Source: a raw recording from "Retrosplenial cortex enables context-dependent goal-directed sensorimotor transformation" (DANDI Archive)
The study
Thirsty head-fixed mice learn to lick for water within 1 s of a 3 ms deflection of one whisker, but only during one of two background noises, which alternate every 20 trials. Licking after a 10 ms tone is always rewarded. The authors study how context affects cortical activity between sensation and movement.

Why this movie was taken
It is one of many recordings, not chosen for what it shows. Awake mouse RD056; widefield fluorescence of left dorsal cortex through cleared skull, no single cells resolved. GCaMP6f in layer 2/3 excitatory neurons (line inferred): brighter means more population calcium, but blood volume also alters brightness (no haemodynamic correction). One dF/F panel, black -1.2%, white +4.4%, relative to each pixel's 25th percentile. Anterior right, lateral up, midline along the bottom; top right corner is outside the brain and can flicker. Fifteen raw frames averaged per frame (0.15 s); 0-29.85 s; pixels 27.8 µm; enlarged 2x. Brown noise (whisker rewarded). Events: 2.9 s whisker, lick ~3.3 s, water; 12.2 s tone, lick ~12.7 s, water; 20.1 s no-stimulus trial, no lick response; 29.6 s tone, lick after clip. Other movements unlisted. Approximate atlas positions (x from left, y from top, %): whisker S1 (36,42), whisker S2 (34,26), auditory (26,18), tongue/jaw S1 (61,41), tongue/jaw M1 (74,52), anterolateral motor (80,66), whisker M1/M2 (70,81), retrosplenial (43,90).

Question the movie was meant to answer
Does cortical brightness change around the whisker, tone and no-stimulus trials and licking, and if so where and when?

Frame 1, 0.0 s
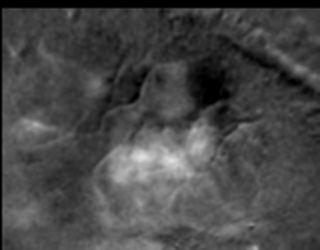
The left dorsal cortex of an awake mouse is being watched through GCaMP6f in layer 2/3 excitatory neurons, whose fluorescence rises as calcium enters during spiking. Each patch pools many cells and their processes. In general, a whisker deflection reaches whisker S1 and S2 through brainstem and thalamus, a tone reaches auditory cortex, and licking engages tongue/jaw sensory and motor areas along with anterolateral motor cortex. The experiment asks how context governs the passage from sensation to action; here brown noise makes the whisker touch worth a lick.

No listed event has happened yet, but the cortex is not uniformly at rest. Calcium signal is raised, by about 2% or more, in a patchy band medial to whisker S1 and tongue/jaw S1, probably limb and trunk somatosensory cortex. Vessels and the anterolateral margin stand out in sharp relief, so the brain is displaced and the animal is probably moving, which could drive this limb band. Whisker S1 is near its reference level and the frontal motor areas are slightly raised, while cortex just lateral and anterior to tongue/jaw S1 is at the bottom of the scale. That low could be reduced activity or more light-absorbing blood, and displacement distorts the reading along vessels.

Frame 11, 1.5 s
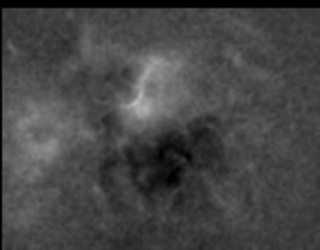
Activity in the somatosensory map is reorganising within fractions of a second, still before any listed event. The limb and trunk band loses its signal first at its anterior end, by about 0.3-0.5 s, as the brain displacement seen at the start settles. A posterior cluster, probably trunk or hindlimb cortex, stays raised until about 1.1 s before it too is lost. Cortex around the auditory site dips at 0.8-1.2 s and then recovers fully.

Between 1.2 and 1.5 s signal rises across the lateral map, most in a new patch between whisker S1 and tongue/jaw S1, probably the face or anterior whisker representation, while limb cortex falls to the bottom of the scale. Calcium entry, perhaps with spontaneous whisking or facial movement, could produce the patch, but its cause is open: the vessel beside it brightens at the same time, as would happen if blood left the area, and smooth lateral rises with brightening vessels also occur in a mouse of this study that expresses calcium-insensitive GFP. The limb low could combine calcium decay, reduced spiking and the delayed blood increase that usually follows activity.

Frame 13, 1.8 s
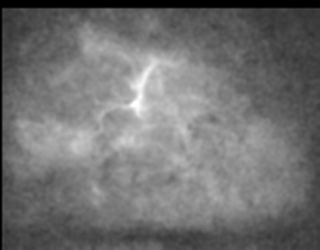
Activity that began as a local face or whisker patch in somatosensory cortex has become a cortex-wide rise, still more than a second before the whisker stimulus. From 1.5 to 1.7 s the patch spreads modestly toward limb cortex, and cortex near whisker S2 brightens. In the next 0.15 s, limb and trunk cortex, frontal motor areas including whisker M1/M2, and a posterior band, probably visual or parietal, all gain signal.

In other awake mice, whisking, body movement or arousal recruits dorsal cortex broadly through corticocortical, thalamic and neuromodulatory inputs, and a similar spontaneous event is possible here. Blood is a serious alternative for the broad part. A mouse expressing calcium-insensitive GFP shows cortex-wide rises just as fast, about 1% in 0.3 s, with the same bright branching vessels and the same dull midline and anterolateral margin; other work also finds GFP and calcium-indicator changes of comparable size (PMC12119086). The local jump of limb cortex, by about 2% in 0.15 s from the bottom of the scale, is faster than that background and is the better candidate for calcium entry.

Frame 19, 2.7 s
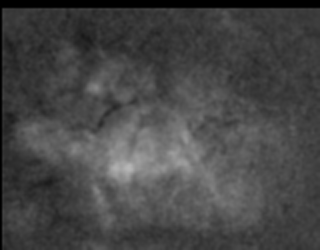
The cortex-wide activation peaks and then collapses before the whisker is touched, so this was a brief spontaneous or movement-related event lasting about a second. Signal climbs until about 2.0-2.1 s, strongest in limb and trunk cortex and in a patch just posterior to whisker S1 and S2. As the rest begins to fade at 2.2 s, a focus flares medial to tongue/jaw S1, probably limb cortex, and it too fades by 2.4-2.5 s. These staggered, sharp local peaks suggest that different body maps were recruited in turn, perhaps by limb or facial movement, although the brain is not visibly displaced as it was at the start. Falling spiking and GCaMP6f decay over a few hundred milliseconds can explain the loss.

At 2.7 s a posterior cluster, probably trunk or hindlimb, rises again, while whisker S1 has fallen back to its reference level with a weak patch left just behind it. The vessel there turns from bright to dark, as expected if it dilates after activity or shifts slightly. The whisker stimulus will therefore arrive on a changing baseline.

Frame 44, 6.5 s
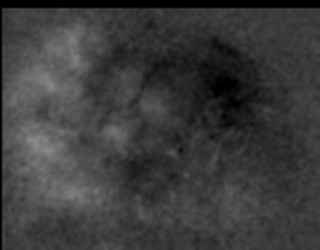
Whisker S1 gives no visible response to the touch: it sits 0.8% below reference in the frame containing the deflection and is unchanged 0.1-0.25 s after it. In another session this mouse's whisker S1 rose by 0.7-0.9% at that delay in each of three trials, so the touch evoked little here, or a fading baseline hid it. Auditory, limb and tongue/jaw signal was also falling at 2.85 s.

The brain shifts from 3.15 s, just before the first detected lick, and stays displaced through 4 s. By 3.3 s tongue/jaw S1, limb cortex, a patch near whisker S2 and, less strongly, frontal areas are raised, with a very bright midline. The sharp tongue/jaw focus fits motor commands and orofacial feedback; the broad frontal and midline gain does not prove calcium entry, since a GFP mouse brightens there around a lick too.

Frontal signal subsides by 3.9 s while limb and trunk cortex is recruited anew, peaking at 4.35 s, perhaps through posture during drinking. Activity then passes forward to a focus at tongue/jaw M1 at 4.8 s. By 5.3 s limb cortex is low along vessel-like branches, suggesting delayed blood increase and calcium decay. Posterior, probably visual, cortex stays raised from 5 s and peaks at 6.3 s; by 6.5 s a new low lies anterolateral to tongue/jaw S1.

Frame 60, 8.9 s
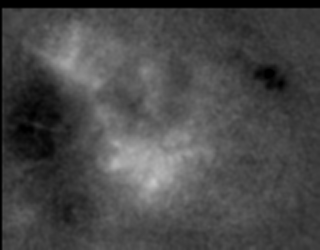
With no listed event, separate sensory maps activate in turn, so the cortex is generating activity of its own or responding to unlisted movement or sound. Most of the posterior and lateral signal fades by 7.2 s, and the low anterolateral to tongue/jaw S1 eases by 7.7 s. A patch near whisker S1 then grows into a focus by 8.1 s, perhaps from self-generated whisking, alongside weaker limb signal.

By 8.4 s that focus has faded and auditory cortex flares sharply. No tone is due until 12.2 s, so an incidental sound or spontaneous firing could explain it. Posterior, probably visual, cortex recovers from an earlier dip by 8.0 s, then falls to the bottom of the scale between 8.1 and 8.4 s and deepens to 8.7 s. In other mice, sound suppresses visual cortex in darkness (PMC6544434), but here the fall starts a frame or so before the auditory flare, so withdrawn drive, decaying calcium or increased blood may contribute.

By 8.9 s auditory signal persists but extends toward whisker S1, while limb and trunk cortex rises strongly. A brief brain displacement at the same moment supports movement. Frontal areas gain only modestly.

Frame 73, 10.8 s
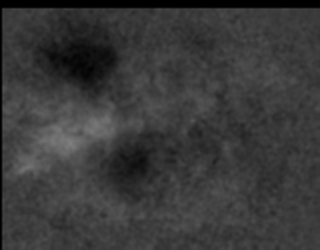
With no listed event, posterior sensory cortex keeps trading activity between maps, while frontal motor areas, after a small gain at 9.0 s, stay near reference and so give no sign of a lick-like motor event. Limb and trunk signal has largely faded by 9.4 s, when auditory cortex flares again and posterior, probably visual, cortex dips. A focus just posteromedial to whisker S1 is present by 9.8 s and persists at 10.2 s. By 10.5 s a band of activity runs from whisker S1 into posterior cortex, which had been low 0.3 s earlier.

Posterior cortex recovers as auditory signal weakens at 9.2 s and falls as it returns, then by 10.8 s is raised while auditory cortex is at the bottom of the scale. Such quick, local reversals weaken the blood explanation for the posterior dips and hint at opposing auditory and visual activity, perhaps through inhibition or shifting thalamic drive. The auditory and limb lows at 10.8 s, about 1.3-2 s after those areas were strongly active, could still include delayed blood increase.

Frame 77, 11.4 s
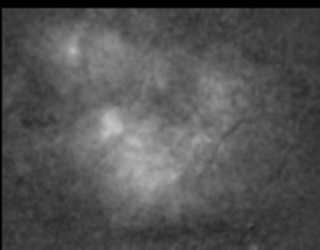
A new somatosensory and auditory activation begins about 0.8 s before the tone, so it is spontaneous or follows an unlisted movement or sound. Until 11.1 s the lows in auditory and limb cortex barely change and posterior cortex stays raised. By 11.3 s a sharp focus has flared just medial to whisker S1, as limb cortex starts to recover. By 11.4 s limb and trunk cortex is strongly active, and cortex around tongue/jaw S1 and just anterolateral to it is moderately raised. Far frontal areas and the retrosplenial strip gain little. Whisking followed by body movement could recruit these maps in turn; a vessel line sharpening medial to tongue/jaw S1 hints at brain motion.

Auditory cortex climbs from near the scale's bottom to a bright focus within about 0.3 s, too fast for blood clearance alone, so renewed calcium entry is likely. Posterior, probably visual, cortex fades as it rises, again supporting opposed activity, though not proving inhibition.

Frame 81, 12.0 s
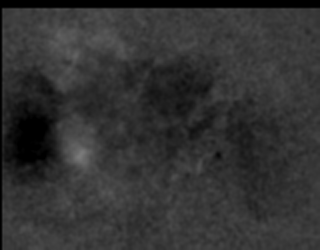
The spontaneous activation ends before the tone, leaving most of the sensory map near or below its reference level at 12.0 s. The focus medial to whisker S1 fades sharply by 11.6 s and limb and trunk cortex by 11.8 s, consistent with reduced spiking and GCaMP6f decay. Cortex between whisker S1 and tongue/jaw S1 then falls lower, and frontal motor cortex dips slightly, so no lick-like activation is evident.

Posterior, probably visual, cortex drops from 11.6 s to the bottom of the scale by 11.8-12.0 s. Local inhibition or withdrawn thalamic drive could contribute, as could blood arriving after its earlier activity. Auditory signal fades over the same period but stays mildly raised; because both decline together, a strict auditory-visual seesaw, suggested earlier, is less likely.

At the anterior edge of this low, a small focus, faint at 11.8 s, sharpens by 12.0 s, probably in higher visual or parietal cortex. Neighbouring posterior areas are therefore behaving differently. It precedes the tone, so cannot be a tone response.

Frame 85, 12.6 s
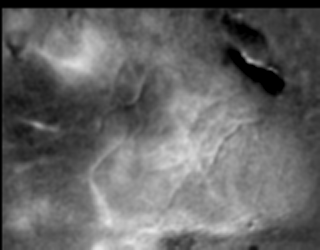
The tone passes from a confined sensory response into widespread activity before the first detected lick. Auditory cortex is near reference at 12.2 s, lights up almost alone by 12.3 s and peaks at 12.4 s, as expected if thalamic input makes its layer 2/3 neurons fire. So sharp a local rise does not occur in calcium-insensitive GFP mice of this study, and it supports the earlier placing of auditory flares here. Frontal motor cortex is still near or below reference when the auditory response starts.

By 12.4 s tongue/jaw and whisker motor areas, anterolateral motor cortex, limb cortex and the midline have all gained signal, about 0.3 s before the lick at ~12.7 s. The brain shifts in this same frame, with sharpened vessels and a dark, bright-rimmed anterolateral margin, so jaw or body movement has probably already begun. Motor preparation may contribute, but it cannot be separated from movement, sensory feedback or the anterior brightening that a GFP mouse also shows around a lick. By 12.6 s tongue/jaw S1 and limb cortex climb further while auditory signal fades.

Whisker S1 and much of posterior cortex stay comparatively low, so recruitment is selective. The small posterior focus is lost by 12.3 s.

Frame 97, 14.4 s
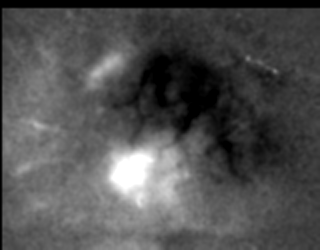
Licking drives orofacial cortex hard, then activity moves stepwise through the body map. By 12.9 s, about 0.2 s after the lick, tongue/jaw S1 peaks with limb and frontal motor cortex, fitting motor output plus touch and water feedback from the mouth. Auditory signal lingers at 12.9 s, then largely fades.

By 13.2 s the peak has contracted to a focus between whisker S1 and tongue/jaw S1, probably lip or face cortex, which persists to 13.5 s and weakens by 13.8 s. Limb and trunk cortex dips at 13.5 s, then is strongly active by 14.1 s and concentrates posteriorly by 14.4 s. This second rise suggests new trunk or hindlimb movement rather than leftover lick activity. Whisker S2 also forms a small patch from 14.1 s, without a matching one in whisker S1.

Face and tongue/jaw cortex reaches the scale's bottom along vessel-like branches about 1.5 s after its peak, probably from delayed blood increase plus calcium decay. Vessel edges soften, so brain motion is subsiding.

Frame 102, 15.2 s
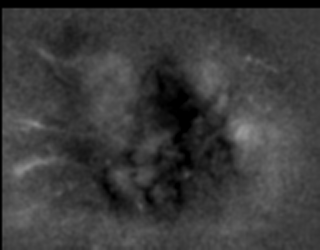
Trunk and limb cortex falls quiet as weaker activity rises in whisker cortex and the orofacial motor area. The posterior focus, probably trunk or hindlimb, drops from the top of the scale to moderate by 14.6 s and then fades more slowly, as expected when spiking stops and GCaMP6f decays. A small limb patch briefly brightens at 14.8 s. By 15.2 s dark, vessel-like channels cut through both areas, so blood is probably increasing there, as it seemed to after licking.

The face and tongue/jaw low deepens at 14.6 s, then retreats from its anterolateral edge. Frontal motor cortex recovers from 14.8 s, with a modest focus at tongue/jaw M1 by 15.0-15.2 s. Renewed mouth movement could drive it, but clearing blood could also lift the signal, and tongue/jaw S1 shows no matching focus.

The narrow whisker S2 patch fades by 14.7 s, then broadens weakly into whisker S1, perhaps through whisking.

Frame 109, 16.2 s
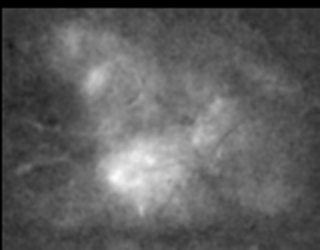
Trunk and limb cortex swings from a deep low to near its strongest signal in about 0.3 s, nearly 4 s before the no-stimulus trial, so an unlisted body movement or spontaneous firing is the likely cause. Its low persists to 15.9 s. By 16.1 s an oval territory has lit up, with smaller patches posterior to whisker S2 and between tongue/jaw S1 and M1. At 16.2 s the oval nears the top of the scale and the rise has spread to whisker S1, auditory and, more weakly, frontal motor cortex. A local jump of about 4% in 0.3 s needs calcium entry; nothing so sharp and local occurs in calcium-insensitive GFP mice of this study. A dark streak near whisker M1/M2 appears only at 16.1 s, probably from slight brain motion, which would fit movement.

Beforehand, posterior, probably visual, cortex brightens at 15.5-15.6 s, then fades by 15.9 s as cortex behind whisker S1 dips; it stays comparatively low during the surge. The tongue/jaw M1 focus also fades by 15.9 s, which favours brief activity over steadily clearing blood.

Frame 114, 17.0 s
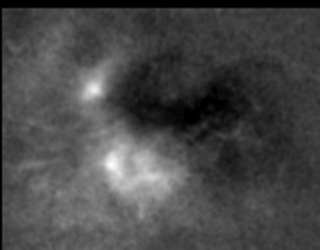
Activity narrows to the rear of the somatosensory map while face and mouth cortex shuts down. Trunk and limb cortex stays active, but its peak concentrates at the posterior edge, strongest at 16.6 s, then weakens. A band along the posterior border of whisker S1 briefly links it to the focus behind whisker S2, which sharpens by 16.6 s and outlasts the auditory patch beside it. Sustained firing, perhaps from continuing trunk or hindlimb movement, would explain this persistence; a sharp line along the anterolateral margin at 16.8 s suggests brain motion.

The patch between tongue/jaw S1 and M1 fades by 16.6 s, then a low deepens from whisker S1 through tongue/jaw S1 to near tongue/jaw M1, reaching the scale's bottom by 17.0 s. GCaMP6f decay and delayed blood increase probably contribute, but the low also covers cortex that was only modestly active, while the strongly active trunk area stays bright. Reduced firing, perhaps through inhibition or withdrawn thalamic drive, is therefore plausible.

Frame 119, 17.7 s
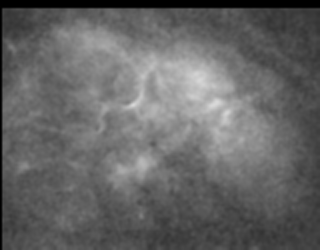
Orofacial cortex switches from its lowest state to strong activity in about 0.6 s. Tongue/jaw M1 begins to rise at 17.1 s and is clearly raised by 17.4 s. A focus just lateral to tongue/jaw S1, probably mouth or face cortex, appears at 17.4 s and overtakes it by 17.6 s. By 17.7 s activity extends through whisker S1 to auditory cortex near whisker S2. The motor area's apparent lead is no more than about one 0.15 s frame and the sensory areas start from a deeper low, so a command preceding feedback cannot be inferred.

An unlisted facial movement is possible, but a lick is less likely: the anterolateral margin darkens only faintly, with none of the strong brain displacement seen at the earlier licks. The vessel lines brighten with the tissue, and similar smooth lateral and frontal brightening occurs in a GFP mouse, so blood leaving the area could add to any calcium rise. The low eases first anteriorly and lasts longest in whisker S1.

Trunk cortex loses its posterior-edge peak by 17.2 s, contracts to a more anterior focus, then fades, as does the patch behind whisker S2. Retrosplenial cortex gains little.

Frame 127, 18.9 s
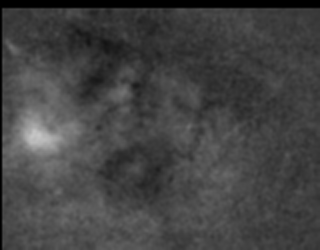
Orofacial activation spreads widely, then ends before the no-stimulus trial as visual cortex takes over. By 17.9 s face and tongue/jaw cortex peaks, with frontal motor and auditory cortex raised. By 18.1 s the peak has contracted to the border of whisker S1 and face cortex, while weaker activity extends through frontal and posteromedial cortex until 18.5 s. The contraction resembles the sequence after the tone-evoked lick, but the strong brain displacement of that lick is absent, so a quieter face or whisker movement, or spontaneous activity, is more plausible than an undetected lick. Much of the last peak follows a bright vessel, and a GFP mouse shows a comparable broad brightening with bright vessels, so part of this event may be blood.

Trunk and limb cortex drops below its neighbours by 18.1 s, about 1.5 s after its strongest firing, fitting delayed blood increase plus calcium decay.

Between 18.5 and 18.9 s most areas collapse together, consistent with a shared drive being withdrawn. Probable visual cortex, only a narrow streak at 18.5 s, flares at 18.6 s while auditory cortex also gains briefly, so the two do not start in opposition. Visual signal then peaks at 18.8 s and persists at 18.9 s as auditory cortex and whisker S2 fall.

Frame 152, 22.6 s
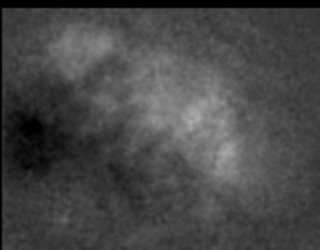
The no-stimulus trial passes without a tone-like auditory response or a frontal motor surge, and the brain is not displaced as it is in licks, yet the cortex keeps cycling spontaneously. By 19.5 s visual activity wanes while auditory and trunk/limb cortex are low; at 20.1 s signal is modest and patchy and stays so to 20.4 s. A small focus behind whisker S1 and weak limb signal appear at 20.6 s, and by 20.7 s trunk and limb cortex surges, with small patches near whisker S2 and at the anterolateral margin. This resembles the surge at 16.2 s, so an unlisted body movement is plausible, and its timing alone does not tie it to the trial.

By 21.5 s trunk activity has collapsed and visual cortex is broadly raised, reaching toward whisker S1. Trunk cortex rises weakly at 21.9-22.1 s, then fades. Face and tongue/jaw S1 gain from 22.2 s, and by 22.6 s auditory cortex joins a band through tongue/jaw S1 to just medial of tongue/jaw M1, perhaps from facial movement.

Visual cortex is still raised at 21.9 s, falls first around a vessel at 22.1 s and is at the bottom of the scale by 22.2 s. That drop within 0.3 s is quick for a blood increase alone; abruptly reduced firing, perhaps through inhibition, probably contributes.

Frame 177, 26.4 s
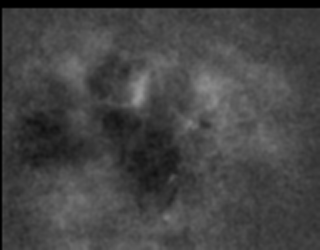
With no listed event, auditory, visual, limb and orofacial cortex take turns being active. Auditory cortex flares at 23.0 s as the signal between whisker S1 and tongue/jaw M1 fades. Probable visual cortex recovers from its low and forms a bright focus by 23.9 s, gives way at 24.2 s to activity around auditory cortex and whisker S2, and returns more weakly at 24.6 s. The dark line crossing it is a vessel.

Auditory cortex flares sharply again at 24.8 s, with no tone. By 25.2 s limb, frontal and auditory cortex are raised together, and at 25.4 s the signal concentrates in limb and trunk cortex, a weaker surge resembling those at 16.2 and 20.7 s and so perhaps another unlisted body movement. Whisker S1's anterior border stays low, so recruitment is again selective. Visual cortex rises again at 25.8 s while auditory cortex is still raised, so their opposition is not obligatory.

A mouth or face focus lateral to tongue/jaw S1 lights up at 26.1-26.3 s and is already waning at 26.4 s, when visual, limb and posteromedial whisker cortex are low. The limb low follows its surge by about 1.2 s, suggesting delayed blood increase plus calcium decay; the visual fall within 0.6 s also suggests firing stopped. The streak beside whisker S1 follows a vessel, so it may not be neural.

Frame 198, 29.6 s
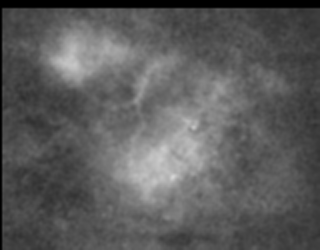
Spontaneous activity passes from orofacial and frontal cortex to auditory cortex, then to limb and trunk cortex, so the second tone arrives on an already active cortex. The mouth focus is lost by 26.7 s and face cortex joins the low. From 27.2 s a posterior, probably visual, patch is active, face cortex rises at 27.3 s, and face, tongue/jaw and frontal motor cortex peak together at 27.6-27.8 s, perhaps during an unlisted facial movement, though without a lick's brain displacement. Signal then shifts back to whisker S1 and posterior cortex at 28.1 s and fades by 28.5 s, leaving a small visual focus. The limb low eases gradually, as expected if excess blood clears.

Auditory cortex reaches the top of the scale at 29.1 s, about 0.5 s before the tone and as strongly as in the tone-evoked response, so an incidental sound or spontaneous firing must be responsible. It dims to 29.4 s and is partly rising again in the 29.6 s frame, which spans the tone, as limb and trunk cortex surges. That limb rise appears in the same frame as the tone, too early to assign to it with confidence. Frontal motor cortex is only modestly raised, so no clear lick preparation has appeared yet.

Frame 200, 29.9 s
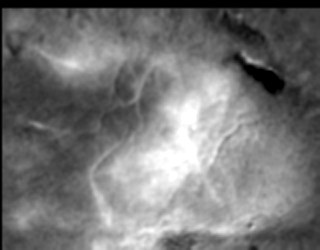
Auditory cortex fires again around the second tone, then frontal and orofacial cortex are recruited before any lick is detected. Auditory signal had dimmed to 29.4 s, was climbing in the frame spanning the tone, and reaches the top of the scale by 29.7 s, about 0.1 s after it, as with the first tone. This rebound is probably tone-evoked, although the spontaneous flare at 29.1 s was just as bright, so another burst cannot be excluded. Limb and trunk cortex, already rising, brightens further, and whisker and anterolateral motor cortex begin a modest rise.

By 29.9 s auditory signal weakens while limb cortex and tongue/jaw S1 near the top of the scale and frontal motor areas rise broadly. The brain begins to shift at 29.7 s and by 29.9 s is displaced as at the earlier licks, with sharp vessel edges, a bright midline rim and a black anterolateral margin. Jaw or body movement has therefore probably started, so the frontal gain cannot be read as lick preparation alone, and part of it may not be calcium, since a GFP mouse brightens similarly around a lick. Whisker S1 and posterior cortex stay low, so recruitment is again selective.

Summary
Layer 2/3 excitatory neurons in sensory, somatosensory and frontal motor maps report population activity through GCaMP6f, and their baseline never settled. A cortex-wide event rose and collapsed at 1.5-2.5 s, before the whisker touch at 2.9 s. The touch gave no visible rise in whisker S1. The brain shifted from 3.15 s, and by the lick at 3.3 s tongue/jaw, limb and, more weakly, frontal cortex were raised; limb and trunk cortex peaked at 4.35 s and was low by 5.3 s.

The first tone gave the clearest sequence. Auditory cortex activated alone at 12.3 s, frontal and limb cortex joined at 12.4 s as the brain shifted, and tongue/jaw S1 peaked at 12.9 s, after the lick. Activity then moved to probable lip or face cortex (13.2-13.5 s) and trunk cortex (14.1-14.4 s). Between trials, limb and trunk, orofacial, auditory and probable visual cortex took turns. Calcium-insensitive GFP mice show broad brightenings of similar speed, including anterior ones around a lick, but not the sharp local flares, which are therefore the safest calcium signals.

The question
The movie answers it partly. The first tone is clearest (12.2-12.9 s): auditory cortex, then frontal, limb and orofacial cortex. The second (29.6-29.9 s) agrees, but an equally bright auditory flare at 29.1 s and a limb surge overlap it. In the whisker trial no S1 response appears 0.1-0.25 s after touch, although this mouse's S1 rose by 0.7-0.9% in three trials of another session; S2 rises only with the lick-time activity. The no-stimulus trial (20.1 s) evokes nothing visible until a trunk surge at 20.7 s like those elsewhere. Frontal gain before each lick starts with brain displacement, so it cannot be called preparation. Single trials and one context prevent claims about context.

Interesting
1. Limb and trunk cortex surges repeatedly without listed events (8.9, 16.2, 20.7, 25.4 s), locally and faster than anything in two GFP recordings, so calcium entry is likely. Unlisted body movement is plausible; clear brain displacement coincides only at 8.9 s, with a slight shift at 16.1 s, so confidence is moderate. Aligning the signal to limb and body video would test it.

2. Auditory and probable visual cortex sometimes move oppositely (9.2-11.4 s), but rise together at 18.6 s, fall together at 11.8-12.0 s and are both raised at 25.8 s; across the clip their signals are essentially uncorrelated. A fixed seesaw is therefore unlikely, though sound can suppress visual cortex in darkness (PMC6544434) and can act through body movement (PMC9905016). Room-sound recording, body video and mapped visual borders would separate these.

3. Orofacial cortex brightens without a listed lick at 17.1-18.1 s, with tongue/jaw M1 ahead by at most one frame. The strong displacement of the true licks is absent, and vessels brighten as in a GFP mouse, so a facial movement, spontaneous firing and blood all remain possible; confidence is low. Face video and a calcium-independent channel would decide.

